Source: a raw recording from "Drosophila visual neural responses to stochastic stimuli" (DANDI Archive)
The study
The authors alter ion channel expression in single cell types of the Drosophila motion-detection circuit and ask how the timing of inputs to the direction-selective T4 (light edge) and T5 (dark edge) cells relates to speed tuning. Flies view visual stimuli during two-photon imaging of the optic lobe.

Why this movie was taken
It is one of many recordings, collected to measure the activity of individual cell types in control and manipulated flies. This is a living female control fly, no manipulation listed (Mi1_GC6f). Mi1 neurons, excitatory medulla inputs to T4, carry GCaMP6f (brighter when calcium rises; 930 nm excitation). One greyscale fluorescence panel. The excerpt is raw frames 7477-8256 of 11368, 4 averaged per shown frame: 195 frames, 0 to 59.69 s, about 0.31 s apart, assuming 13 Hz (the series header says 3 Hz, taken as an error). Averaging hides faster changes. The stimulus during this clip is not stored. Scale not recorded; orientation may be rotated or mirrored. Lightly smoothed, fixed contrast, enlarged 2x. Frames appear already motion-corrected; black margins or jumps can remain, and 5 raw frames were moved back. Horizontal stripes or uniform flicker are probably stray stimulus light. The clip was not chosen for its content and may be uneventful.

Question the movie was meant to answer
Does fluorescence in Mi1 neurons change over time during the session, and if so where and with what time course?

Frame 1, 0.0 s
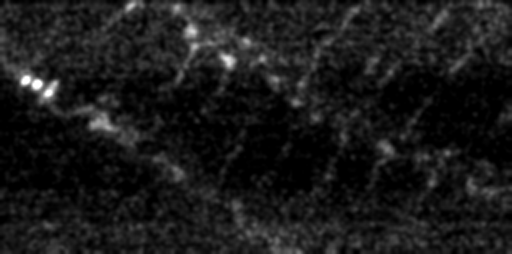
Mi1 neurons are columnar cells of the fly medulla, with one in each retinotopic column, so each reports brightness at roughly one point in visual space. In other work, photoreceptors inhibit lamina L1 cells when light rises, L1 then releases less inhibitory glutamate onto Mi1, and Mi1 depolarises. It passes this ON signal as acetylcholine to T4 dendrites in layer M10. T4 compares inputs that arrive with different delays, so Mi1's response timing helps set the speeds to which T4 is tuned. This control fly supplies unmanipulated Mi1 activity, with GCaMP6f reporting calcium as a slower proxy for voltage.

Here the Mi1 arbors form two slanting rows of swellings, with thin neurites crossing the dim neuropil between them. This fits repeated columns sampled at two layers of branching, probably two of the M1, M5 and M9/10 arbors, though I cannot assign which. Many neurites look broken, probably because the optical plane cuts them obliquely.

GCaMP6f signal is uneven: three neighbouring profiles at one end of a row are far brighter than the rest, while most terminals are faint. That could mean higher calcium, more indicator or better focus; one frame cannot separate these, and the stimulus is unknown.

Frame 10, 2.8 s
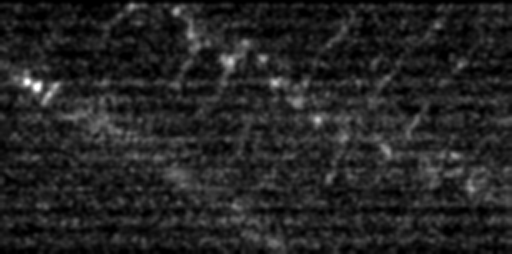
Mi1 calcium may fall in part of one row as the fly's screen changes at 2.8 s. Until 2.5 s the trio fluctuates around a high level. At 2.8 s its GCaMP6f signal, with the background of the same rows subtracted, is about 25% lower, and the arbor beside it is down by about a third. The stray light there has not dropped, so it does not explain the loss; a focus shift still could. In the other row, one terminal brightens at about 1.2 s and is dimmer by 1.8 s, which does not clearly exceed the frame-to-frame scatter.

The broad background bands, probably screen brightness changing over tens of milliseconds, give way to fine, regular stripes, about 14 per frame. If the scan fills the 77 ms raw frame, that is roughly 180 per second, probably the display's own refresh and too fast for the photoreceptors. The fly would then see a nearly steady screen, with few brightness increments to relieve L1's inhibition of Mi1.

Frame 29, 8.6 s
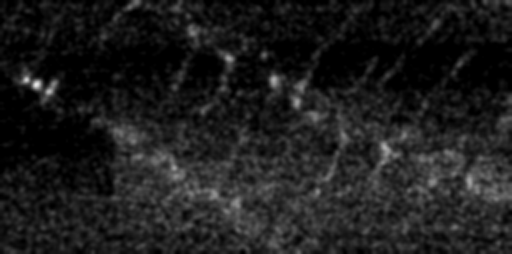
Mi1 arbors brighten together at 8.0 s, probably a shared calcium rise as the fly's screen begins to fluctuate again. Through the fine stripes, from 2.8 to 7.7 s, the trio and the arbor beside it stay at a low level without a trend. When the stripes give way to broad zones, the trio's background-corrected signal rises by about 40% within 0.3 s and the neighbouring arbor roughly doubles, brightening along its length. Farther along the same row, and in some terminals of the opposite row, smaller gains appear at the same moment; the forked terminal does not clearly join.

Stray light cannot supply this: at 8.3 s the trio lies in a nearly black zone and is at its brightest so far. A rise in separate arbors that keep their outlines fits brightness increments relieving L1's inhibition of Mi1.

The sudden dimming of the trio and its neighbour at 8.6 s is probably not a calcium fall. The dark area around them ends at a straight edge, as if part of a realigned raw frame were missing there.

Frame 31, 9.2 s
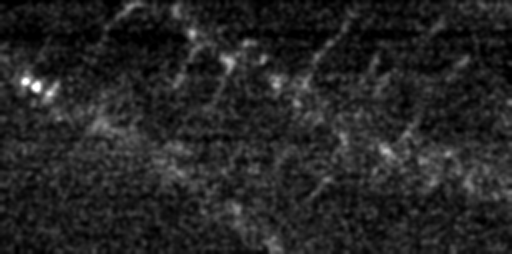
Mi1 calcium has probably relaxed partway from its peak at 8.0 to 8.3 s. With the missing patch gone, the trio's GCaMP6f signal is again about 10 to 15% above its level during the stripes, while the arbor beside it has fallen nearly back. A fast rise followed by a smaller plateau would fit adaptation in the circuit or the changing light sequence; the movie cannot separate them.

The rest of the row dims as its light zone fades, and different stretches of neurite come into view in each frame, as if the plane cuts the columns at a slightly shifting depth. Within the trio the two outermost profiles hold more than the third at 9.2 s, which such a shift could produce. The three profiles together span only about half the spacing between neighbouring columnar neurites, so they are probably swellings of one column's arbor, or at most two, rather than three columns. In the other row, one terminal is sharp at 8.9 s and fainter at 9.2 s, too brief to call a response.

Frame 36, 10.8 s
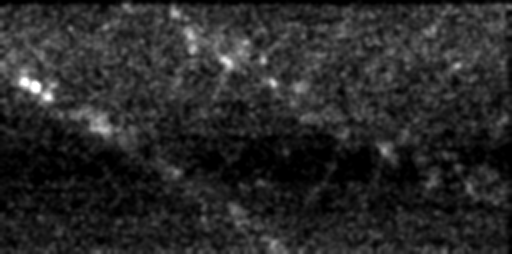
The column holding the trio, and the arbor beside it, show a second brightening within this period of fluctuating light. The trio's GCaMP6f signal slips to a low at 10.2 s, close to its level during the stripes, then climbs by about a quarter to 10.8 s, when the two outermost profiles are brightest and broadest. The neighbouring arbor gains about three quarters over the same two steps.

The stray light over these rows also rises, but the gain remains after the background of the same rows is subtracted. Both could have one cause: a brighter screen adds stray light and, by relieving L1's inhibition, excites Mi1. The opposite row's forked terminal shows no matching rise, so the response is local or differs between columns. Several neurites lose definition at 10.8 s, so focus or tissue movement could contribute. Two brief spots below the trio at 9.8 s appear in one frame only, away from any arbor, and are probably an artefact.

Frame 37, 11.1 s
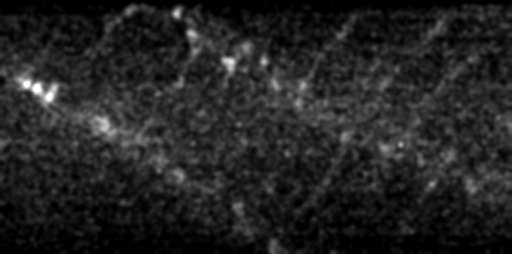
Mi1 calcium in the trio and the arbor beside it probably stays raised, while the columns shift slightly relative to the optical plane. Summed over its three profiles, the trio's background-corrected GCaMP6f signal is almost unchanged from 10.8 s, and the neighbouring arbor stays well above its level during the stripes. The distribution changes instead: the two outermost profiles are narrower, the third gains a bright side branch that joins it in a V, and the arbor turns from a diffuse patch into a partial ring. Redrawn outlines with a similar total fit different parts of the same arbors coming into focus.

Other Mi1 processes agree: in the other row several terminals sharpen and long stretches of neurite appear at once, while other terminals in that row fade or blur. Activity across many columns could brighten some of them, but movement explains the mixture better. A small added response near the third profile remains possible.

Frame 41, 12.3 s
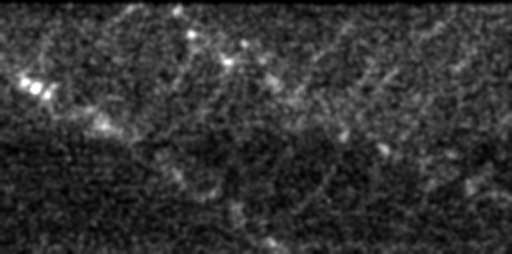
Mi1 calcium in the trio and its neighbouring arbor probably remains above the level seen during the stripes, on top of changes in depth. From 11.4 to 12.3 s the trio's background-corrected signal stays about 15 to 35% above that level, highest at 12.0 s when the stray light there has fallen. The arbor dips at 11.4 s and is high again from 11.7 s.

Depth still changes what is seen: a thin process leads from the third profile toward that arbor at 11.7 s, is lost at 12.0 s and partly returns at 12.3 s, and the arbor goes from ring to faint streak, branched patch and compact spot. Neurites cannot grow and retract that fast, so brain pulsation or the fly's own movements probably shift the tissue.

In the other row, one terminal faint at 11.4 s is bright and compact from 11.7 to 12.3 s, even as the background around it drops at 12.0 s. A local calcium rise is possible, but its sharper outline also fits better focus.

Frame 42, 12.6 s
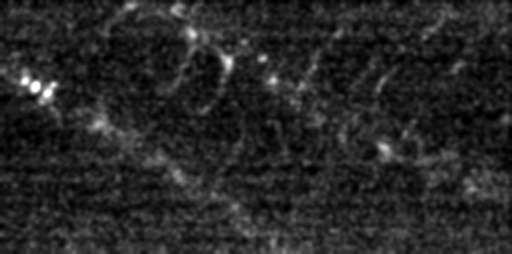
Mi1 arbors in the trio keep their raised calcium signal as the stray light over them halves, so this signal comes from the arbors themselves. Their background-corrected GCaMP6f level is slightly higher than at 12.3 s, mostly in the third profile, and the neighbouring arbor also holds.

The columns have probably shifted a little through the optical plane at the same time. In the opposite row, two terminals that were compact spots at 12.3 s now continue into long curved neurites reaching toward the other layer, as expected of columnar cells whose processes link their layers of branching. Such lengths cannot grow in 0.3 s. The terminals themselves change little, while another terminal farther along fades into a diffuse patch and a neurite nearer the trio's row disappears. That mixture favours a change of depth over calcium filling the neurites, and the lower background helps the thin processes stand out.

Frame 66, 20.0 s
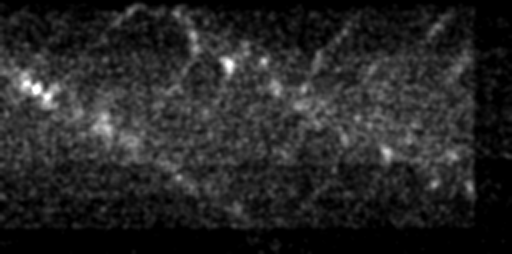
Mi1 calcium probably falls and rises with the fly's stimulus over these 7 s. When the fine stripes return at 12.9 s, the trio's background-corrected GCaMP6f signal drops by about a third within two frames, and the arbor beside it falls too. Both stay low until 17.5 s. At 17.8 s the stripes end and several arbors brighten at once: the neighbouring arbor doubles within one frame, the forked terminal gains about 40%, the trio climbs by nearly half by 18.5 s, and other terminals in both rows gain less. Stray light over the trio is the same just before and just after, so it cannot explain the step.

Stripes began at 2.8 and 12.9 s and ended near 8.0 and 17.8 s, so the screen probably alternates about every 5 s between a steady and a fluctuating state. Mi1, as an ON cell, should gain calcium from the increments of the fluctuating state even if mean light is unchanged.

The third profile also changes outline, so depth adds to the variation. The blank margins at 20.0 s mark a large frame realignment.

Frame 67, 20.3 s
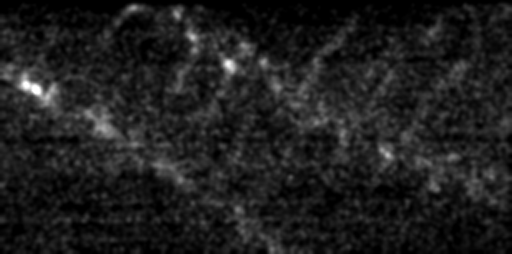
Mi1 calcium in the trio and the arbor beside it probably stays raised while the screen fluctuates. The trio's background-corrected signal is unchanged from 20.0 s although the light zone over it lifts, and the forked terminal loses only a little. The arbor beside the trio shrinks from a broad patch to a narrow oblique streak; it also loses some signal beyond the background, but remains above its level during the stripes.

The far terminal in the opposite row that was bright at 20.0 s is already dimmer and splits into two small spots, while terminals beyond it become diffuse. A single-frame gain that ends with a changed outline fits a shift in depth better than a column's light response. The third profile again opens into a V, as at 11.1 s, which may mean the plane has returned to a similar depth. With the blank margins gone, both rows can be followed farther, so the processes appearing there are newly sampled, not newly active.

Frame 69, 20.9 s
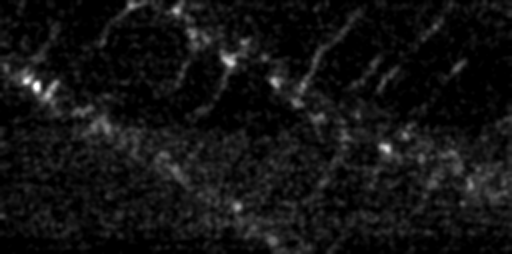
Mi1 calcium probably dips here as the screen goes dark. From 20.3 to 20.9 s the trio's background-corrected GCaMP6f signal falls by about 15% and the arbor beside it by about 30%, while stray light over the field reaches its lowest level so far. Less light would restore L1's inhibition of Mi1, although a small loss of focus could also contribute.

The dark background shows the columnar architecture more clearly: the forked terminal gains a continuous curved neurite toward the trio's layer, and parallel neurites stand out beyond the opposite row. The trio's two outermost profiles separate into compact spots, while the third becomes an oblique rod roughly parallel to those neurites, so it is probably a stretch of process rather than a terminal. Steadier tissue may help as well.

One terminal farther along the opposite row is faint at 20.6 s and bright and compact at 20.9 s. A response confined to that column is possible, but it has varied like this before.

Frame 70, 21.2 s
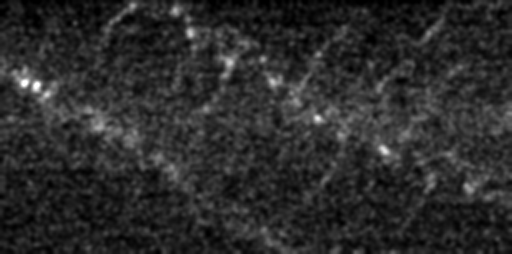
Mi1 arbors have not yet recovered from the dark moment at 20.9 s, although stray light has returned over the field. The neuropil between and beyond the two rows brightens even where no arbor lies, yet the forked terminal loses about a quarter of its background-corrected signal, and the trio and the arbor beside it are slightly lower still. Added light cannot dim an arbor. Because the low level is shared by both rows, a brief fall in calcium probably contributes, with GCaMP6f lagging behind the light.

Depth has also changed: the forked terminal's fork is redrawn, the parallel neurites beyond are shorter or fainter, and the trio's third profile shrinks from a rod to a small spot. These features cannot come from calcium alone.

The terminal that became bright at 20.9 s remains bright and compact without climbing further. Nearer the forked terminal, another sharpens from a diffuse patch into a bright spot. Either could be one column responding to local light, or the tilting plane.

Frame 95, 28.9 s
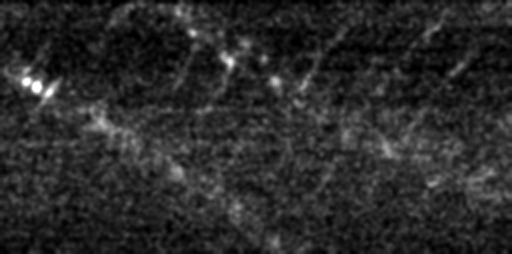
Mi1 calcium probably rises, falls and rises again with the stimulus. At 21.5 to 21.8 s, just after light returns to the screen, both rows brighten: the arbor beside the trio more than doubles, the forked terminal nearly doubles and the trio gains about a third. When the fine stripes return at 23.1 s the trio drops by about a quarter within a second and stays low until 27.7 s, with the neighbouring arbor also low; the forked terminal falls less.

The stripes end at 28.0 s, and the same arbors step up in one frame: the neighbouring arbor doubles, the trio gains about 20%, and the forked terminal and the far end of the lower row gain less. The trio then has less stray light over it than during the stripes, so its gain comes from GCaMP6f. This third such step keeps the 10 s rhythm and strengthens the case for a calcium response to fluctuating light.

By 28.9 s the trio remains high while the neighbouring arbor has fallen back partway. The third profile is then a sharp spindle with thin extensions, so focus adds to its apparent gain.

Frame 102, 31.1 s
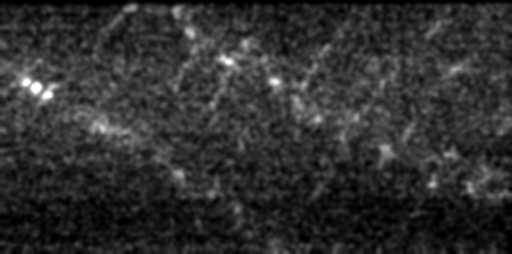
Mi1 arbors in the trio settle from the step at 28.0 s to a plateau that lasts through this interval. Apart from a dip near 29.5 to 29.8 s, their summed, background-corrected GCaMP6f signal stays about a fifth or more above its level during the last stripes, and the neighbouring arbor is mostly raised too. A fast rise and a lower plateau would fit adaptation to continuing fluctuation.

The dip at 29.5 s is different. The outermost profile, the neighbouring arbor and the forked terminal dim, yet the trio's middle and third profiles stay bright; the forked terminal spreads into a triangle and the next terminal along smears into a streak. Losses with changed outlines, unequal within one small group, fit brief tissue movement better than falling calcium.

When background nearly vanishes around the lower arbors at 30.5 s, thin neurites and terminals there remain visible, confirming that the zones are not silenced neuropil. The forked terminal's neighbour is brightest at 31.1 s, but a single frame with added background cannot establish a response in that column.

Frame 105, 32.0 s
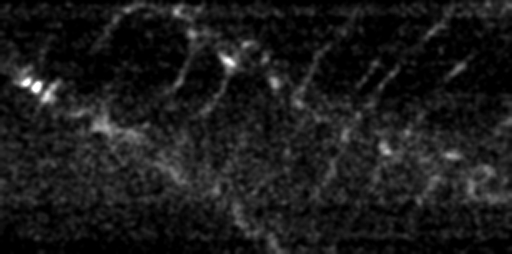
Mi1 arbors in the trio keep their raised calcium signal as stray light leaves much of the field. At 32.0 s the background over them is nearly dark, yet their GCaMP6f signal is slightly above its level at 31.1 s, so the plateau cannot be stray light. The arbor beside them also stays above its level during the stripes.

The dark background again shows columnar anatomy. The forked terminal trails a curved neurite toward the trio's layer, as at 20.9 s, a second neurite runs beside it from the adjacent column, and parallel neurites stand out beyond the opposite row. Recurrence of the same curve suggests fixed anatomy returning to view, not newly active processes.

The forked terminal's neighbour, brightest at 31.1 s, is already dimmer at 31.4 s and stays below that level, so its gain was not sustained. The forked terminal thins into a Y at 31.4 s and regains a bright body by 31.7 s, and the trio's third profile opens into paired oblique strands, both probably cut at a different depth.

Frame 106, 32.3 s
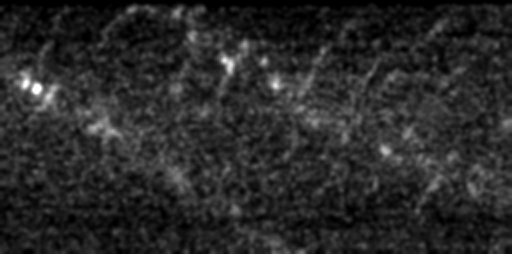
Mi1 arbors are slightly dimmer than at 32.0 s but still above their level during stripes. After the returning stray light is subtracted, the trio's outermost and middle profiles each lose about a tenth, and the neighbouring arbor and the forked terminal fall by a similar amount. So small a shared change could be a calcium fluctuation or a loss of focus.

The columns have probably shifted in depth. The forked terminal reopens into the Y seen at 31.4 s, and its long curved neurite shortens to a stub. The adjacent column's neurite almost vanishes, although the background there has risen, so added light alone cannot explain the loss. An outline that returns within a second fits tissue moving back and forth through the plane, perhaps with brain pulsation or the fly's own movements.

Farther along that row, one terminal changes from a two-lobed body to a compact spot of similar brightness, while the next fades. The forked terminal's neighbour gains slightly, within its earlier fluctuations and under more background.

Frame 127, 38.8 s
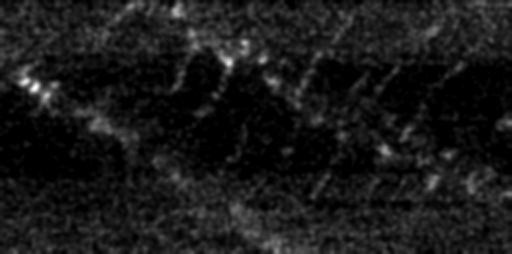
Mi1 calcium probably falls and rises once more with the fly's stimulus. Fine stripes run from 33.2 to 37.5 s, and over that time the trio's background-corrected signal averages about a quarter below its level before them, with the arbor beside it also low. As broad zones return, the trio steps up by about a quarter at 38.2 s and the neighbouring arbor by about 40%; the forked terminal gains about 20%. The step keeps the 10 s rhythm but is weaker than the earlier ones, perhaps because the light sequence differed or the plane had drifted. By 38.8 s, with the screen dark over these rows, part of the gain has gone.

A few columns past the forked terminal, one terminal is compact at 33.2 s, diffuse at 34.5 s, sharp and bright at 35.7 s, then an oblique streak by 38.8 s; its changing outline favours depth shifts.

At 38.8 s the neuropil between the rows is almost black, yet the trio and the curved neurites of two adjacent columns remain visible, so these processes carry their own GCaMP6f signal.

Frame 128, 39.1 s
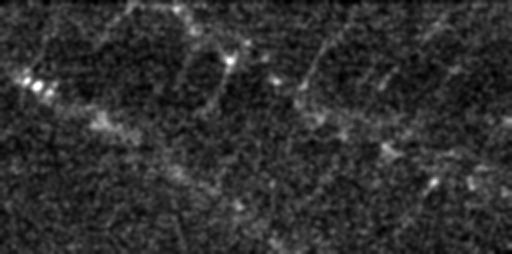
Mi1 arbors brighten slightly as light spreads evenly over the field. After the new background is subtracted, the trio gains about 6%, and the neighbouring arbor and the forked terminal about 20%. The direction is that expected of ON cells when the screen brightens, but these gains are within the frame-to-frame scatter.

The arbors are also cut at a slightly different depth. The neurite of the column adjacent to the forked terminal fades although the area around it has brightened, and the trio's third profile shrinks to a small bead as its middle neighbour becomes rounder and slightly brighter. The forked terminal condenses into a compact bright spot with its curved neurite still attached, and a few columns farther along a beaded neurite becomes a smooth line ending in a small swelling. A thin process also appears beside the trio's outermost profile. Gains and losses of structure within 0.3 s fit a small depth shift or less motion blur.

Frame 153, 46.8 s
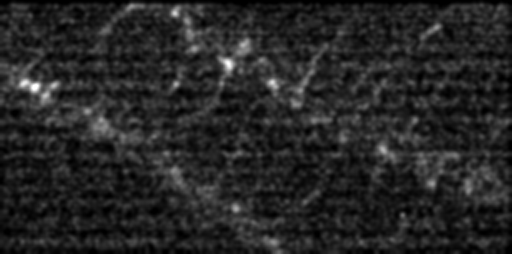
Mi1 calcium probably falls again when the steady phase returns. Before it, while the screen fluctuates, the arbor beside the trio peaks at 39.4 s and 40.9 s and the forked terminal is high in several of the same frames. The trio's plateau is lower than in earlier cycles. Fine stripes begin at 43.1 s, and the trio's background-corrected signal drops by about a third by 43.7 s, while the forked terminal falls less and varies less than before. The trio had a shorter low near 41.5 to 41.8 s, so not every change follows the stripes.

The trio then recovers partway by 46.5 s while the stripes persist. No visible change on the screen explains this. Slow adaptation, unrecorded stimulus detail or drift in depth could.

Depth probably contributes: the third profile alternates between V and blur, the neighbouring arbor breaks from a patch into fragments and partly re-forms, and at 45.5 s only the trio's middle profile is bright.

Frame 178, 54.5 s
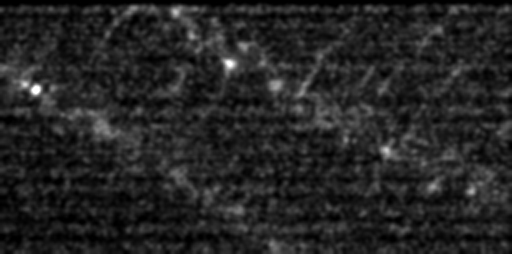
Mi1 arbors in both rows brighten together at the next stimulus change. As stripes give way to broad zones around 48.0 to 48.3 s, the trio's background-corrected signal rises by about a third by 48.9 s, the arbor beside it by about half, the forked terminal by about a quarter, and other terminals by less. Such steps have now followed the end of each stripe period, with one cycle lasting about 10 s, so calcium driven by fluctuating light is the best explanation.

Stripes return at 52.9 to 53.2 s. The trio holds briefly and then falls by about a quarter to 53.5 s, and the arbor and the forked terminal dip with it by 53.8 s. A lag of roughly half a second fits calcium and GCaMP6f decaying after the drive stops.

At 54.5 s the trio's middle profile is bright and round while the outermost is weak and the third nearly gone. These profiles probably belong to one or two columns, so the divergence points to depth. The forked terminal's curved neurite, long at 50.5 and 53.2 s and short at 52.0 and 54.5 s, agrees.

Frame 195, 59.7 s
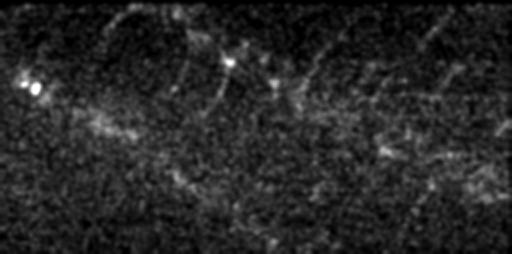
Mi1 arbors end the clip with another shared brightening. Fine stripes persist to 57.8 s with the trio and its neighbouring arbor low. At 58.2 s broad zones return, the arbor beside the trio nearly doubles, the forked terminal gains about half, the trio more than a third, and the far end of the lower row brightens as well. The rise repeats about 10 s after the last. At 58.8 s the trio remains high although stray light over it is almost gone, so the signal is its own. By 59.7 s the neighbouring arbor has fallen back partway.

The trio's profiles respond unequally. The middle one stays bright throughout and looks largest from 58.8 s; the outermost partly recovers by 55.4 s; the third opens into a V by 57.2 to 58.8 s, then blurs, and no longer reaches its early brightness. Slow depth drift probably explains this.

At 58.8 s parallel neurites of many columns stand out in a dark zone, again showing columnar anatomy rather than activation.

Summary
Mi1 neurons carry the ON signal through each medulla column. In other work, light inhibits L1, relieving its glutamatergic inhibition of Mi1 (PMC6845231), which then excites T4 through acetylcholine; GCaMP6f reports the resulting calcium indirectly. Here two rows of arbors, probably two layers of branching, are joined by thin neurites. The background alternates about every 5 s between fine regular stripes, probably a steady screen showing only display refresh, and broad zones, probably fluctuating brightness. Mean stray light is nearly equal in both. Arbors brighten together each time the zones begin (8.0, 17.8, 28.0, 38.2, 48.3 and 58.2 s), most strongly in the bright trio and the arbor beside it, then settle to a lower plateau and dim when stripes return. Outlines also change within 0.3 s, as at 11.1 and 32.3 s, so small depth shifts add to the signal.

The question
Yes. In the 1.2 s after each of six zone onsets, the trio's profiles average about 20 to 40% above the preceding stripes, the neighbouring arbor about 60% (30 to 70%), and the forked terminal about 20%. Several other terminals gain 10 to 30%; a few show no clear change. The trio then stays about 15 to 20% up until the stripes return. Stray light cannot explain this: in the darkest zone frames the trio is still about 30% brighter than in the stripes, and two linking neurites barely change. Repetition on a 10 s rhythm makes random movement unlikely. Three other control flies show the same alternation with brighter Mi1 arbors during zones. The cause is probably calcium driven by brightness increments, but the stimulus record is missing. Faster responses are hidden by averaging.

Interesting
1. The response is uneven: strong in the trio and the next arbor, weak elsewhere. These columns may view a more effective part of the screen, express more GCaMP6f or lie better in focus. Receptive-field mapping and a co-expressed red marker would separate these.

2. Mi1 calcium rises although mean light hardly changes. An ON cell that signals increments more strongly than decrements would do this, with the decline to a plateau reflecting adaptation. I hold the first with moderate confidence. Varying flicker contrast at fixed mean light would test both.

3. The trio's profiles diverge: all are bright at 0 s, but the third loses roughly 40% over the minute while the middle one holds. They span about half a column's spacing, so they probably belong to one or two columns, and slow depth drift is likelier than separate calcium levels. Repeated depth stacks would tell.

